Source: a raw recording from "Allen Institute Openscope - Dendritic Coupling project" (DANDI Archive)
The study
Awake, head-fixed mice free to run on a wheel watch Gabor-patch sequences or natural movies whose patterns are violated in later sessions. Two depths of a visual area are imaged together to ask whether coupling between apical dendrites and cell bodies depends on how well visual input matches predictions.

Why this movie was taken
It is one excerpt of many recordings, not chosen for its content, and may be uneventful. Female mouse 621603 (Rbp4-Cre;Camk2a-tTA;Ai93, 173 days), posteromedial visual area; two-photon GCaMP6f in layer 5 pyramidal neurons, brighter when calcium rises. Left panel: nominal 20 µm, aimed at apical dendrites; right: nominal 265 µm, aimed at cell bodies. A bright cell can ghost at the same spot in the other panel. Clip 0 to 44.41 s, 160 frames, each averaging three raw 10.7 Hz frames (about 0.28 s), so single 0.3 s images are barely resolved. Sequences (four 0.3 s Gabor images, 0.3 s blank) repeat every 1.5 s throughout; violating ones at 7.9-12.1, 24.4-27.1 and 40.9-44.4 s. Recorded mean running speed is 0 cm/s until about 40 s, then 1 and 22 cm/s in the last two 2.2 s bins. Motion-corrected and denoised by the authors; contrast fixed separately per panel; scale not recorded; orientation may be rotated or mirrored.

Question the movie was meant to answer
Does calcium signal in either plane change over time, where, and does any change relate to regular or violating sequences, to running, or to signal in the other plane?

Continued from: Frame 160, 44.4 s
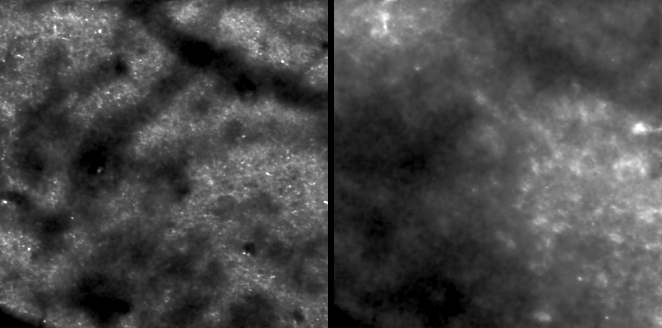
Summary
Layer 5 pyramidal neurons link a superficial tuft, where feedback arrives, to deeper dendrites and somata through an apical trunk. Spikes travelling up or dendritic calcium spikes can raise calcium at both ends. Here, individual elements mostly fired bursts of about a second or less. Tuft and deep elements rose together at 2.8–3.1 s, more widely at 5.0–5.3 s, and again near 19.8, 21.2, 23.5, 31.6 and 41.9 s; a pairing at 8.9 s is weakened because the tuft branch fired again at 16.5 s without its deep point. Other events stayed in one plane: deep bursts at 11.7, 14.8 and 32.1 s, the tuft group at 15.9 s, and a set of edge tuft branches at 35.2–35.5 and again at 37.1–37.4 s. A rounded deep structure active at 29.6–29.9 s was a plausible small soma. The strongest burst began by 39.7 s in a process beside the vessel shadow and peaked around 40.2–40.5 s. Beneath these events, both planes brightened faintly and diffusely together, mainly at 3–5.5 and 38–43 s.

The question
The movie answers this partly. Calcium clearly changes in both planes, locally and briefly. Offset but laterally close tuft and deep events coincide about twice as often as when one plane is shifted in time, while distant ones do not. This modestly supports coupling, which other work finds strong in visual layer 5 neurons (PMC6974354), but no connection is visible and no pair was seen to repeat. Violations bring no consistent change: superficial events ran at about 0.5, 3.0 and 2.1 per second in the three violating runs and 2.2–4.0 in regular stretches. The strongest burst and the last diffuse rise began before the 40.9 s violation. Sparse events also occur on a blank screen in another recording of this mouse. Running is unresolved: it is recorded only at the end, in coarse bins overlapping that violation. Identified neurons, raw traces and many repeats would be needed.

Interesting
1. One arm of the deep partial ring fires alone at 27.4 s and again at 40.8 s, and a lower part of that side at 41.9–42.2 s. The ring, at least twice as wide as the rounded soma candidate, may be several dendrites passing close together rather than one soma. Confidence is moderate. A high-resolution z-stack, with correlations between ring segments, would test this.

2. The burst beside the vessel shadow leaves a weak copy at the same place in the superficial plane at 40.2 s, and the deep branched process does so faintly at 38.3–38.5 s. Crosstalk from bright deep sources is therefore real, and same-place coincidences should not count as coupling. Confidence is good. Unmixing the raw planes would measure it.

3. The diffuse signals of the two planes rise and fall together (correlation about 0.9) and do so in other recordings of this mouse while it sits still. Shared neuropil activity or arousal could do this, but so could laser drift, crosstalk or slight brain movement. The shared change is clear, its cause is not. A calcium-independent red label and pupil recording would separate these.

